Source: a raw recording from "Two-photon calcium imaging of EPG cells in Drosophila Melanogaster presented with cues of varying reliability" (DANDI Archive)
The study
Head-fixed Drosophila walk on an air-supported ball with a bright stripe and/or wind as direction cues. The study asks how cue reliability shapes the head-direction signal, and how cues are combined and learned.

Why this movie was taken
One of many recordings, not chosen for what it shows. Adult female, fly 36, 60D05/GCaMP7f; the stripe is the only cue, in closed loop (moving with the fly's turns), after a block pairing stripe and wind. Two-photon imaging of EPG (compass) neurons in the protocerebral bridge, which runs across the frame; each half maps the full circle of directions. GCaMP7f brightens with calcium. Top: fluorescence, mean of 12 planes. Bottom: rise above each pixel's 20th percentile; leftover brain movement also shows there. 183 frames, 0 to 59.49 s, about 0.33 s apart, 3 volumes averaged per frame; smoothed, rigid motion correction, rotated, possibly mirrored; no scale. Depth is lost. Cumulative heading (degrees, sampled every 1.5 s): 0 at 0 s, 24 at 6 s, -44 at 13.5 s, -1 at 16.5 s, -42 at 24 s, about -32 from 25.5 to 34.5 s, 4 at 37.5 s, -54 at 39 s, -56 at 45 s, 7 at 51 s, about -10 from 52.5 s.

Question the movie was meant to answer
Where along the bridge is EPG activity, and does it change as the fly turns or stays still?

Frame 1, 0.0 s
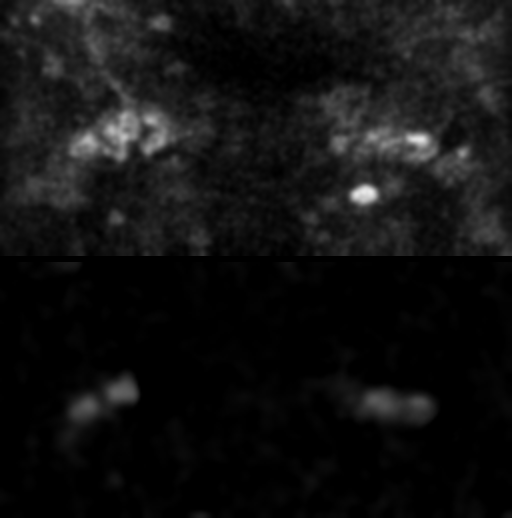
EPG neurons are the fly's compass cells. Each has dendrites in a wedge of the ellipsoid body and sends an axon to one glomerulus of the protocerebral bridge, where its calcium is read here with GCaMP7f. From other work, recurrent excitation and broad inhibition confine activity to one bump around the ring. Turning signals push the bump, and visual input through ring neurons anchors it to the scene. Because each half of the bridge carries the full circle, one bump should appear as two copies that slide in the same direction along the bridge. This recording tests whether they do so as the fly turns, and whether they hold still when it does, with only the stripe as an external cue.

The compass already holds a heading: calcium is raised in one patch per half, each spanning about two neighbouring glomerular-sized spots, while the bridge near the midline is quiet. The paired patches fit two copies of one bump. The innermost bright glomerulus of one half fluoresces without rising above its baseline, so its brightness probably reflects indicator level or resting calcium. The compact bright body beside the other half likewise shows no rise. Heading zero is only the reference, so one frame cannot say which direction this bump encodes.

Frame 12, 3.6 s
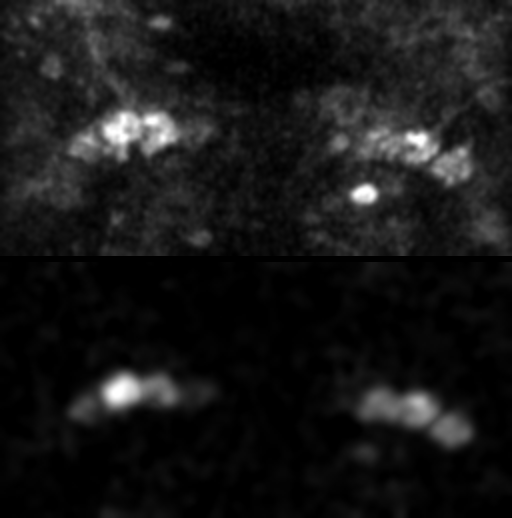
The compass bump strengthens and then moves, with both copies sliding the same way along the bridge, as expected when one bump is written into two full-circle maps. After an early dip shared by both halves, EPG calcium recovers in the same glomeruli. Then, between 2.9 and 3.6 s, activity spreads toward the midline in one half and away from it in the other. There, the outermost glomerulus joins in, while the outer glomerulus of the first half fades.

Heading stays at 0, 0 and -1 degrees at 0, 1.5 and 3 s, so the fly has not visibly turned before the shift begins, and no sampled turn accounts for it. A brief turn after 3 s or jitter of the bump could. The older glomeruli stay active, consistent with a shift of less than a full glomerulus, though slow indicator decay also widens the bump. In other recordings the bump strengthens with turning speed (PMC9729112); here calcium rises while heading is still level, so leg movement or arousal may come before any turn.

The inner glomerulus that showed no rise earlier now does, so it was an EPG glomerulus near its resting level.

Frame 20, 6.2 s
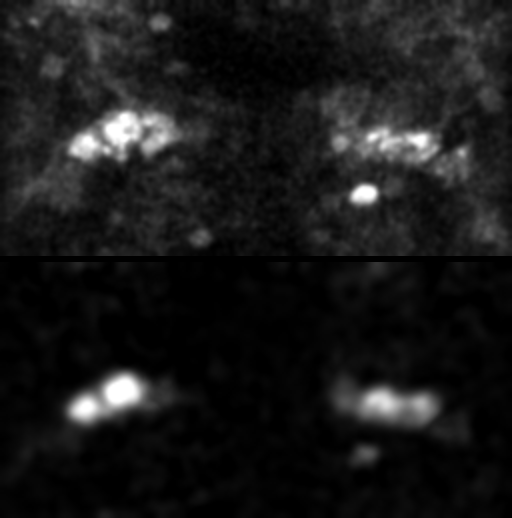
The compass bump swings back, undoing the earlier shift, and both copies do it together. By 4.6 s EPG activity has moved away from the midline in one half and toward it in the other. The bump then flips back at 5.2 s, re-exciting the glomeruli it had just left, and returns by 6.2 s. The first half's outer glomerulus is now strongly active and its inner one nearly quiet, while the other half's outermost has faded and its midline-side edge has risen. Brain movement would not easily produce such matched exchanges between fixed glomeruli.

Heading goes from -1 degree at 3 s to 20 at 4.5 s and 24 at 6 s, so the swing by 4.6 s probably follows this positive turn, with turning input favouring EPG neurons on its leading side as inhibition silences the trailing ones. The 5.2 s flip falls between samples, so a small counter-turn and jitter of the bump are both possible. With heading at 24 degrees the bump is still close to the glomeruli it held at zero, so the match between heading and bump position has already slipped by roughly half a glomerulus.

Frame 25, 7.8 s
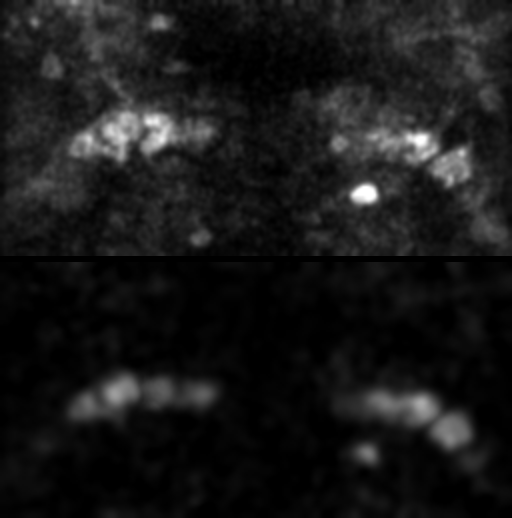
The compass bump holds its position for about a second, then moves off quickly. Through 7.2 s, EPG calcium builds in the first half's two outer glomeruli and, in the other half, shifts slightly toward the midline edge. From 7.5 s the old peak falls, and by 7.8 s both copies have jumped the same way: the first half recruits its inner glomerulus and another still closer to the midline, while the other half's outermost glomerulus switches on strongly.

The low, broad profile probably comes from a bump in transit, with calcium lingering behind and still rising ahead, blurred by averaging volumes. A truly widened or briefly weakened bump is also possible. A negative turn is the likely driver: heading falls from 24 degrees at 6 s to 13 at 7.5 s and -4 at 9 s, bracketing the jump.

The compact body beside the bridge has brightened steadily since about 3 s and does not follow the bump. It stays in place as it does so, which makes sideways brain movement an unlikely cause; slow calcium rise in a cell body or a small shift in depth could explain it.

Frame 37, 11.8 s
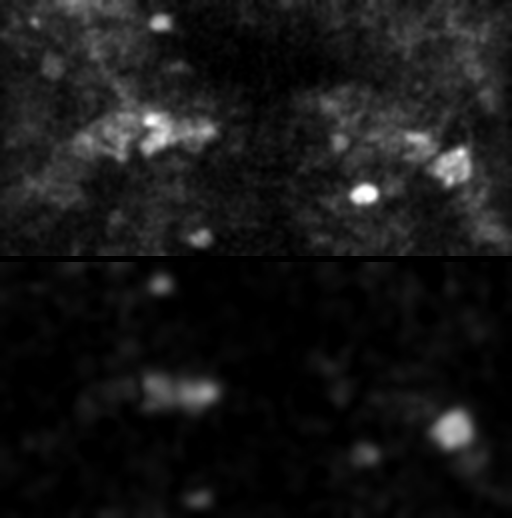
The compass bump spreads, narrows partway back, then jumps to a new heading. Until about 9.8 s, EPG calcium stays raised across four glomeruli of the first half and three or more of the other. By 11.1 s it has narrowed: the first half's middle glomerulus dominates, and the other half's outermost has faded. The outer glomerulus that was strong at 7 s stays much weaker, so the bump has not returned all the way. By 11.8 s the balance has tipped the other way. Only the first half's two midline-side glomeruli and the other half's outermost remain active, so both copies moved the same way by about 0.8 of a glomerulus.

The old peak's loss within 0.7 s suggests inhibition silenced it as new EPG neurons took over. From other work, a glomerulus spans about 45 degrees, so the shift matches the fall in heading from 2 degrees at 10.5 s to -34 at 12 s.

The roughly two-second spread is too long for a single fast transit. Heading goes from -4 to 2 degrees meanwhile, so small repeated swings or a truly wider bump are likelier. Off-bridge spots also brighten, but brain movement wouldn't produce this matched exchange.

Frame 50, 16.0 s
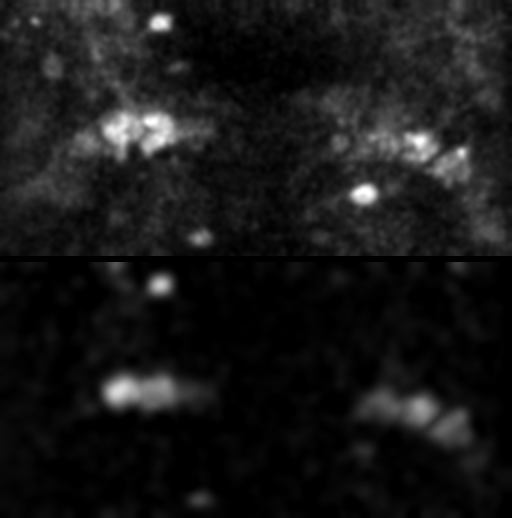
The compass bump holds its new heading for about three seconds, edging slightly farther, then returns. By 14.7 s, EPG calcium in the first half has concentrated in the most midline-side glomerulus, while the other half recruits a spot just beyond the glomerulus I called outermost, so that one is probably not the end of the row. The glomeruli abandoned earlier fall to their lowest levels, consistent with inhibition and calcium clearance keeping them quiet. The last part of this creep is not explained by a sampled turn, since heading eases from -44 degrees at 13.5 s to -31 at 15 s.

At 15.4 s both copies start back, and by 16.0 s the first half's middle glomerulus peaks while the other half's peak shifts one glomerulus toward the midline. Heading goes from -31 degrees at 15 s to -1 at 16.5 s, so a positive turn probably drove this. The broad profile suggests a bump in transit with lingering calcium.

A compact body near the first half brightens until about 15 s while the one beside the other half fades. It could be a tuned EPG cell body, though movement remains possible.

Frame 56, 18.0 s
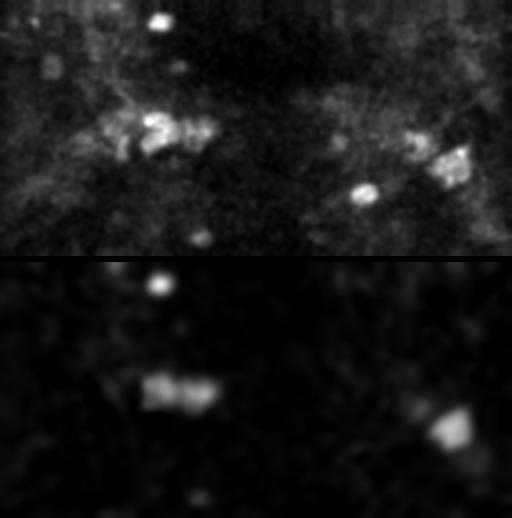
The compass bump completes its return, then swings back toward the heading it had just left. By 16.3 to 16.7 s, EPG calcium is concentrated in the first half's middle glomerulus and the other half's two midline-side glomeruli. Heading is -1 degree at 16.5 s, so the return is probably a correct update. From 17.0 s the first half's midline-side glomeruli rise while its middle peak falls, and by 17.3 s the other half's outermost glomerulus takes over. By 18.0 s the abandoned glomeruli are nearly quiet, probably through inhibition plus calcium clearance.

Heading falls to -27 degrees at 18 s, so a new negative turn probably drove the swing. The pattern resembles 11.8 s, when heading was near -34 degrees, suggesting a repeatable map between heading and bump position. The bump moves by about one glomerulus, roughly 45 degrees, for this 26-degree turn, so the match is only approximate.

The compact body near the first half dims at 16.7 s and recovers by 18.0 s, rising again with the midline-side glomeruli. That strengthens the case for a tuned EPG cell body.

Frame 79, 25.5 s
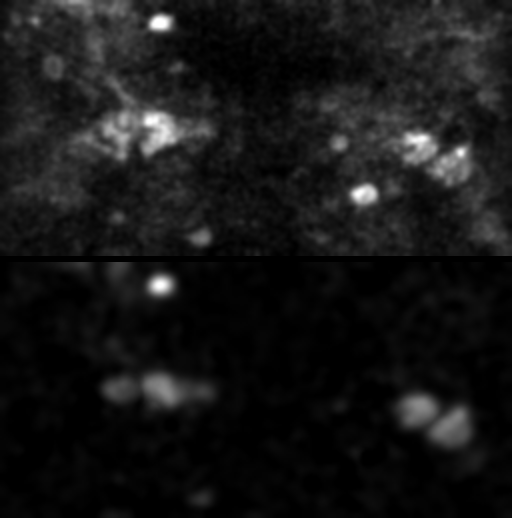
The compass bump swings back and forth twice, then settles between the extremes and weakens. At 19.3 and 22.9 s, EPG calcium spreads partway back into the first half's middle glomerulus and the other half's midline-side one, without leaving the glomeruli it came from. At 20.6 to 21.6 s and again at 24.2 s, both empty while activity concentrates in the first half's most midline-side glomerulus and the other half's outermost, with the spot beyond it joining in. Inhibition probably silences the trailing neurons on each swing.

Heading is -42 degrees at 21 and 24 s, when the bump is at its extreme, and -25 at 22.5 s, when it has partly returned, so alternating turns probably drive these swings and the map repeats. The 19.3 s swing has no counterpart in the samples, which read -27 at 18 s and -28 at 19.5 s.

By 25.5 s heading is -33 degrees. The lower, three-glomerulus profile fits a fly slowing to a stop, with less movement-related drive. The shift since 24.2 s, over half a glomerulus, looks larger than this 9-degree turn, so lingering calcium, an unsampled turn or bump drift may contribute.

The compact body near the first half peaks with the midline-side glomeruli, again suggesting a tuned EPG cell body.

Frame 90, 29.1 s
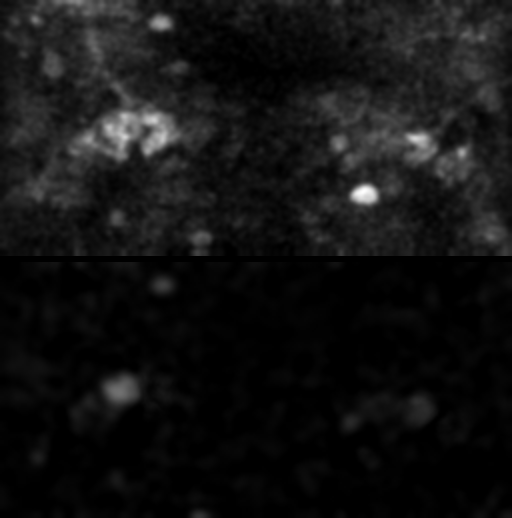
The compass bump weakens and drifts while the fly holds its heading near -32 degrees. EPG calcium shifts first from the first half's midline-side glomeruli to its middle one, which rises by 26.1 s as they fade, while the other half's outermost glomerulus loses ground to its midline-side neighbour. After a partial swing back at 27.8 s, calcium drops sharply by 28.4 s, leaving mainly the first half's middle glomerulus and faint activity in that same midline-side neighbour of the other half.

The matched shift, with one glomerulus rising, is more than lingering calcium decaying. Reduced movement-related drive probably lowers the bump, and a weak bump may be less firmly held by the stripe. Heading stays within a degree or so at every sample, so brief turns between samples could explain the 27.8 s swing, but less easily the lasting shift.

The position has moved toward the one held at heading -1, so the repeatable map I proposed is looser than I thought. The compact body near the first half dims along with the midline-side glomeruli, still consistent with a tuned EPG cell body.

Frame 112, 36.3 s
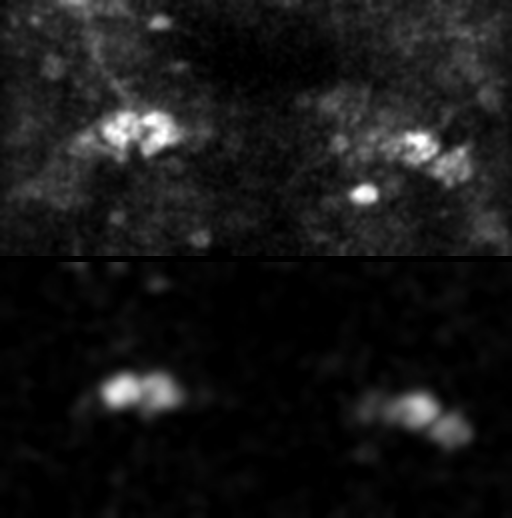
The compass bump almost disappears while the fly keeps its heading, then returns strongly around the time it next turns. EPG calcium falls close to its lowest levels in both halves by 30.4 s and again at 32.7 and 35.0 s. These troughs need not mean silence, because the display subtracts a low baseline and a weak bump could be lost. What little remains at 31.4 to 32.7 s includes the other half's outermost glomerulus, so the drift I described at 29.1 s may not have lasted.

A brief, matched recovery at 34.0 s occurs with heading still near -32 degrees, perhaps from leg movement or a small turn between samples. By 36.3 s two neighbouring glomeruli per half are strongly active. Heading goes from -32 degrees at 34.5 s to -25 at 36 s and 4 at 37.5 s, so turning-related drive probably restored the bump, amplified by recurrent excitation.

The compact body near the first half stays dim as the adjacent midline-side glomerulus surges. The glomerulus closest to the midline is nearly silent too, so if the body is a tuned EPG cell body it probably belongs to that glomerulus.

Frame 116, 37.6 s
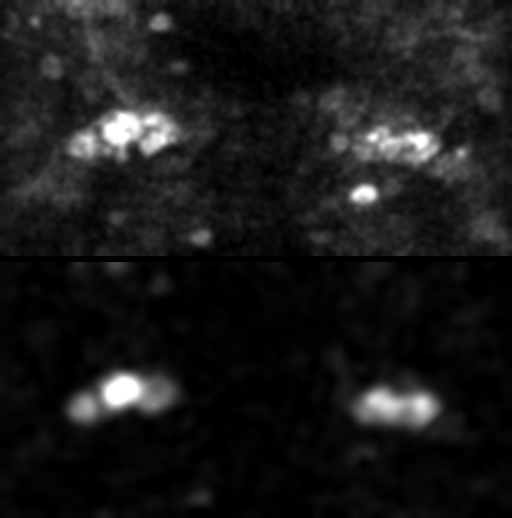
The compass bump slides back toward the glomeruli it used near heading zero, in two steps separated by a brief reversal. From 36.3 to 36.9 s, EPG activity moves away from the midline in the first half and toward it in the other, whose outermost glomerulus fades. That glomerulus partly recovers at 37.3 s as the first half's outer edge dims. By 37.6 s it is nearly quiet again, while its two midline-side neighbours are about equally active and the first half recruits its outer glomerulus.

Heading rises from -25 to 4 degrees between 36 and 37.5 s, so a turn probably drove the slide. The first half's middle glomerulus remains the peak, which fits a turn smaller than one roughly 45-degree glomerulus. The same direction of movement accompanied the return to -1 degree by 16.5 s, supporting a loosely repeatable map. The slide is about as large as the turn and starts from where the bump reappeared, so it shows self-motion and stripe moving the bump together rather than the stripe correcting an earlier error. The 37.3 s setback is matched in both halves, so a small counter-turn or bump jitter is likelier than brain movement.

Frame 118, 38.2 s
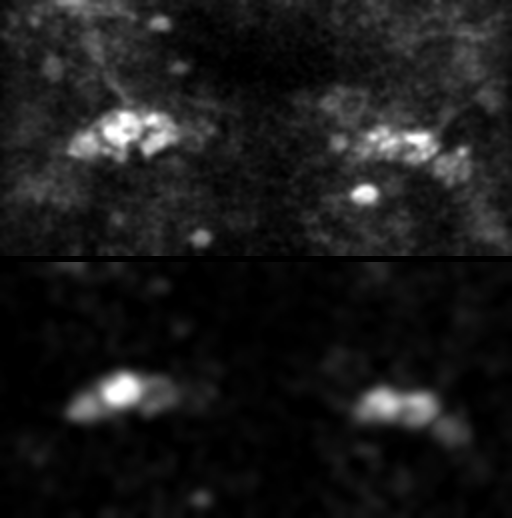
The compass bump reaches the end of its return slide, then starts back toward the glomeruli it used at negative headings. By 37.9 s EPG calcium has shifted farther away from the midline in the first half, where the outer glomerulus rises sharply and the inner one fades, and toward the midline in the other half. By 38.2 s that outer glomerulus has dropped and the inner one partly recovers, with a faint rise still nearer the midline, while the other half's outermost glomerulus switches on.

Heading is 4 degrees at 37.5 s and -54 at 39 s, so a fast negative turn has probably begun. Turning input would be recruiting EPG neurons at the leading edge, the same ones active near -42 and -44. The old peaks persist, so the broad, lower profile probably mixes lingering calcium with new activity, blurred by volume averaging. One frame can't yet establish a completed shift, but the matched change in both halves argues against brain movement.

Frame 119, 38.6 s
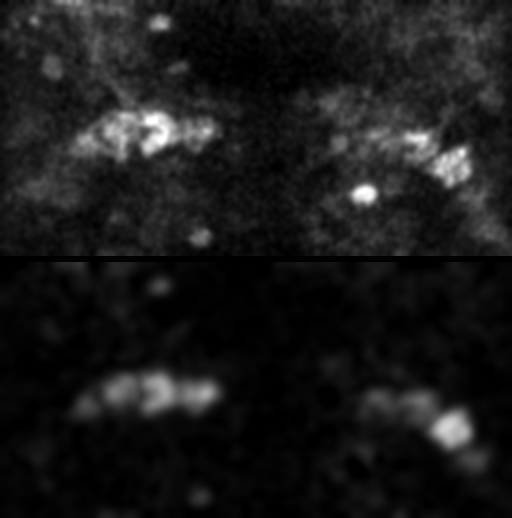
The compass bump is now clearly jumping toward its negative-heading glomeruli, which confirms the reversal suspected at 38.2 s. In one volume-averaged step, EPG calcium falls sharply in the first half's middle glomerulus and climbs in the two midline-side ones, including the innermost, which was almost silent. In the other half the outermost glomerulus becomes the peak, its two midline-side neighbours drop, and the spot beyond it begins to rise. Both copies have moved the same way by roughly one glomerulus.

Heading falls from 4 to -54 degrees between 37.5 and 39 s, so a fast turn is the likely driver: turning input excites the leading EPG neurons while inhibition shuts down the trailing ones. The first half remains spread over four glomeruli, probably because calcium from the old position is still clearing as the new one builds. Recruiting the same glomeruli as near -44 and -42 supports the map surviving the near-disappearance.

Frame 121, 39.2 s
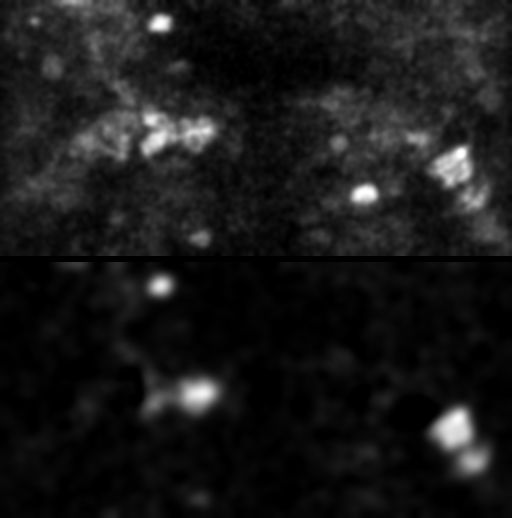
The compass bump finishes its jump and settles into a compact peak, as expected once the turn is over: heading is -54 degrees at 39 s. By 38.9 s EPG calcium has collapsed in the first half's outer glomeruli and in the other half's two midline-side ones. By 39.2 s the first half's innermost glomerulus dominates while its neighbour fades. The other half's outermost stays strong as the spot beyond it rises, so both copies are still edging the same way. The trailing EPG neurons were probably inhibited, and the broad profile at 38.6 s was therefore a brief transit, not a lasting widening.

The compact body near the first half brightens progressively, lagging the innermost glomerulus and still rising at 39.2 s, and a faint thread now appears between its vicinity and the bridge. This strengthens the tuned cell-body interpretation, with the thread perhaps its neurite. Calcium builds more slowly in a cell body than in axon terminals, which would explain the lag.

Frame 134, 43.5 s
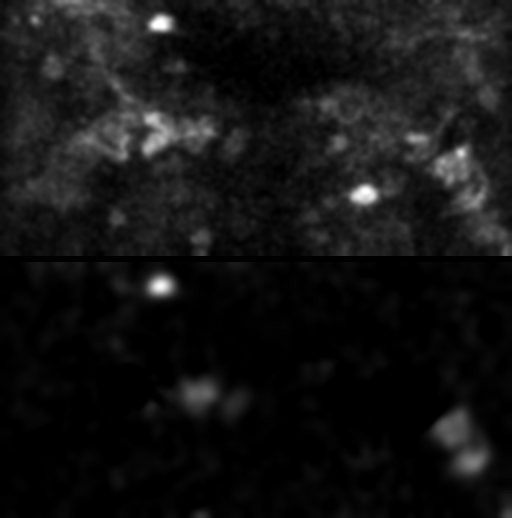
The compass bump stays on the negative-heading glomeruli but weakens, making one small swing back on the way. At 39.9 s both copies edge further in the direction of the turn, with the spot beyond the other half's outermost glomerulus brightening. Faint activity also appears even closer to the midline in the first half, so the glomerulus I called innermost is not the end of the row. By 41.2 s they have partly retreated, by about a third of a glomerulus: the first half's neighbouring glomerulus matches the innermost while that far spot fades. The bump then slides forward again as EPG calcium roughly halves by 43.5 s.

Heading goes from -54 degrees at 39 s to -44 at 40.5 s and -37 at 42 s, so a positive turn probably drove the retreat. It then stays near -38, yet the bump creeps back in the negative-turn direction, opposite to the drift near -32 degrees. A weak bump is therefore loosely held here too, and its drift does not favour one direction, unless an unsampled turn is responsible. Reduced movement drive probably lowers its amplitude.

The compact body stays bright as the bridge dims, perhaps because calcium clears more slowly from a cell body than from axon terminals.

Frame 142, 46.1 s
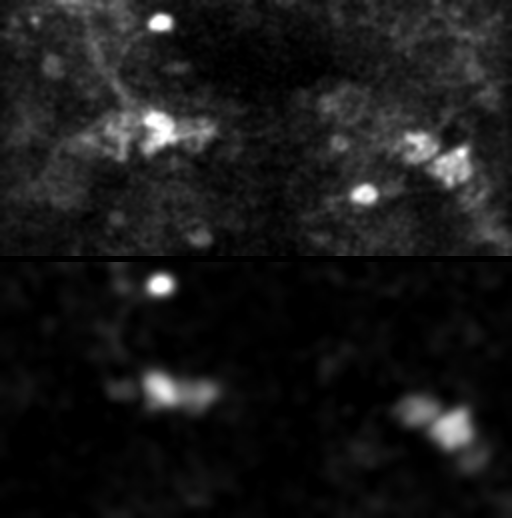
The compass bump regains strength almost in place, then starts back toward the heading-zero glomeruli. By 44.5 to 44.8 s EPG calcium has risen sharply in the same glomeruli that had dimmed, including the one nearer the midline in the first half and the far spot in the other. Both copies edge on by only about a quarter of a glomerulus. Heading falls from -38 degrees at 43.5 s to -56 at 45 s, so the recovery comes with a negative turn. Turning-related drive probably raised the bump's gain, amplified by recurrent excitation, while the weak bump had already crept in that direction.

From 45.1 s both copies slide back the same way. The first half's neighbouring glomerulus switches on and leads by 46.1 s, while the other half's far spot fades and its midline-side glomerulus joins in. Heading rises to -22 degrees by 46.5 s, so a positive turn probably drives this.

The compact body's brief dip at 45.1 s is shared by the one beside the other half, so brain movement is likely. The thread, clearest at 45.8 s, curves from near that body toward the bridge, supporting a neurite.

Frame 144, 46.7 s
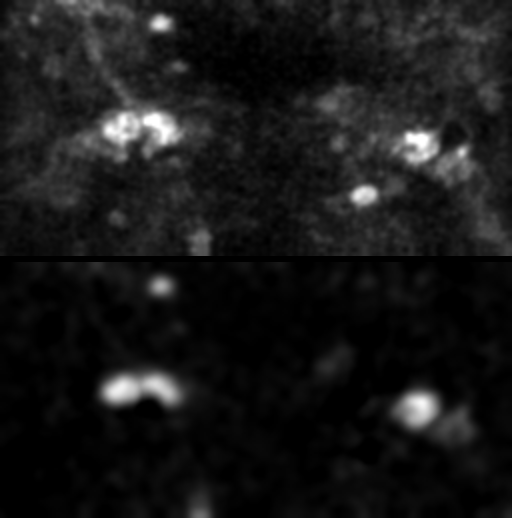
The compass bump sweeps quickly toward the heading-zero glomeruli, carrying on the move that began at 45.1 s. In about 0.6 s both copies slide roughly half a glomerulus the same way. In the first half, EPG calcium drains from the innermost glomerulus while the middle one climbs from faint to match the earlier peak beside it. In the other half, the far spot goes quiet, the outermost glomerulus dims and its midline-side neighbour takes over. The peaks stay strong throughout, so the bump is being moved rather than collapsing and re-forming. Turning input probably excites the leading neurons while inhibition quiets the trailing ones. The fly is turning the right way at the right time: heading rises from -56 degrees at 45 s to -22 at 46.5 s and 0 at 48 s.

The compact body and its thread fade after the innermost glomerulus does, as expected for a tuned cell body with slower calcium clearance. However, a spot below the bridge distorts at 46.7 s and the body beside the other half dips too, so brain movement contributes to that dimming.

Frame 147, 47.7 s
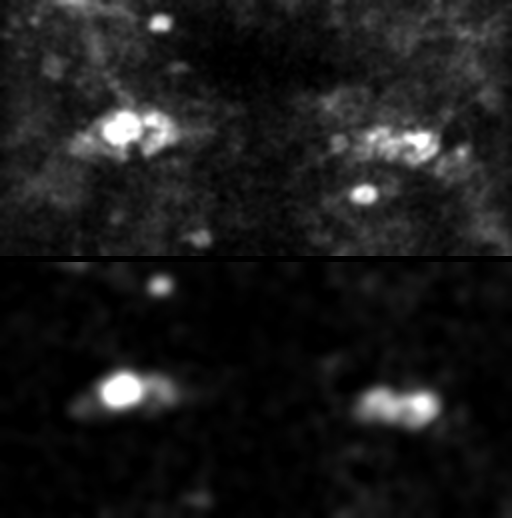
The compass bump keeps moving toward its heading-zero glomeruli, now more gradually. In the first half, EPG calcium concentrates in the middle glomerulus as its midline-side neighbour fades, and by 47.7 s the outer one starts to rise. In the other half, the outermost glomerulus falls quiet by 47.4 s while a second one nearer the midline climbs almost to match the peak. Turning input and shifting stripe input probably favour these leading neurons.

One half now has a single dominant glomerulus and the other a near-equal pair. From other work, neighbouring ellipsoid body wedges project to opposite bridge halves, offsetting the two maps by about half a glomerulus, so one bump can produce this asymmetry. The pattern closely resembles 37.6 s, when heading was about 4 degrees, and heading is -22 degrees at 46.5 s and 0 at 48 s, so the fly is again close to zero and the map has repeated.

The compact body has lost roughly two fifths of its rise since 46.1 s, well behind the innermost glomerulus, which is already near silent. Slow clearance from a tuned cell body would do this.

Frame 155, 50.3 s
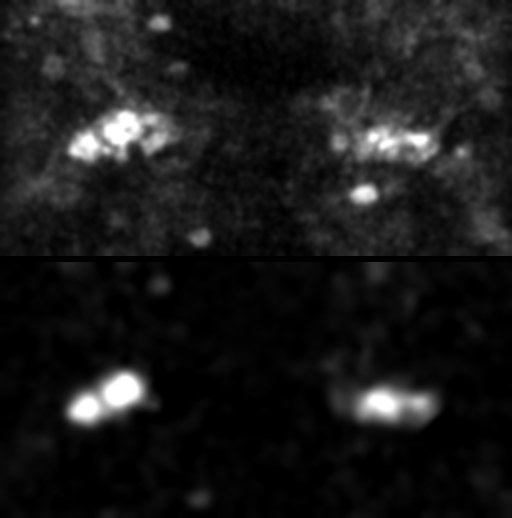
The compass bump moves a little past its heading-zero glomeruli, creeping at first and then stepping forward. By 48.7 s EPG calcium has drained from the first half's midline-side glomerulus and begun rising in its outer one, while the other half's activity leans toward the midline. A small matched setback at 49.4 s suggests a brief counter-turn or bump jitter. From 50.0 s the outer glomerulus climbs sharply to join the middle one, and the other half's midline-side glomerulus takes over as peak.

Heading is 0 degrees at 48 s, 5 at 49.5 s and 7 at 51 s, so the direction fits a slow positive turn. The bump moves about 0.4 of a glomerulus, nearly 20 degrees, which is more than the turn, so drift or brief unsampled turns may add to it. The pattern resembles 37.9 s, near heading 4 degrees.

The compact body near the first half now fades steadily, seconds after the midline-side glomeruli declined. The one beside the other half stays bright, favouring a tuned cell body with slow clearance over brain movement.

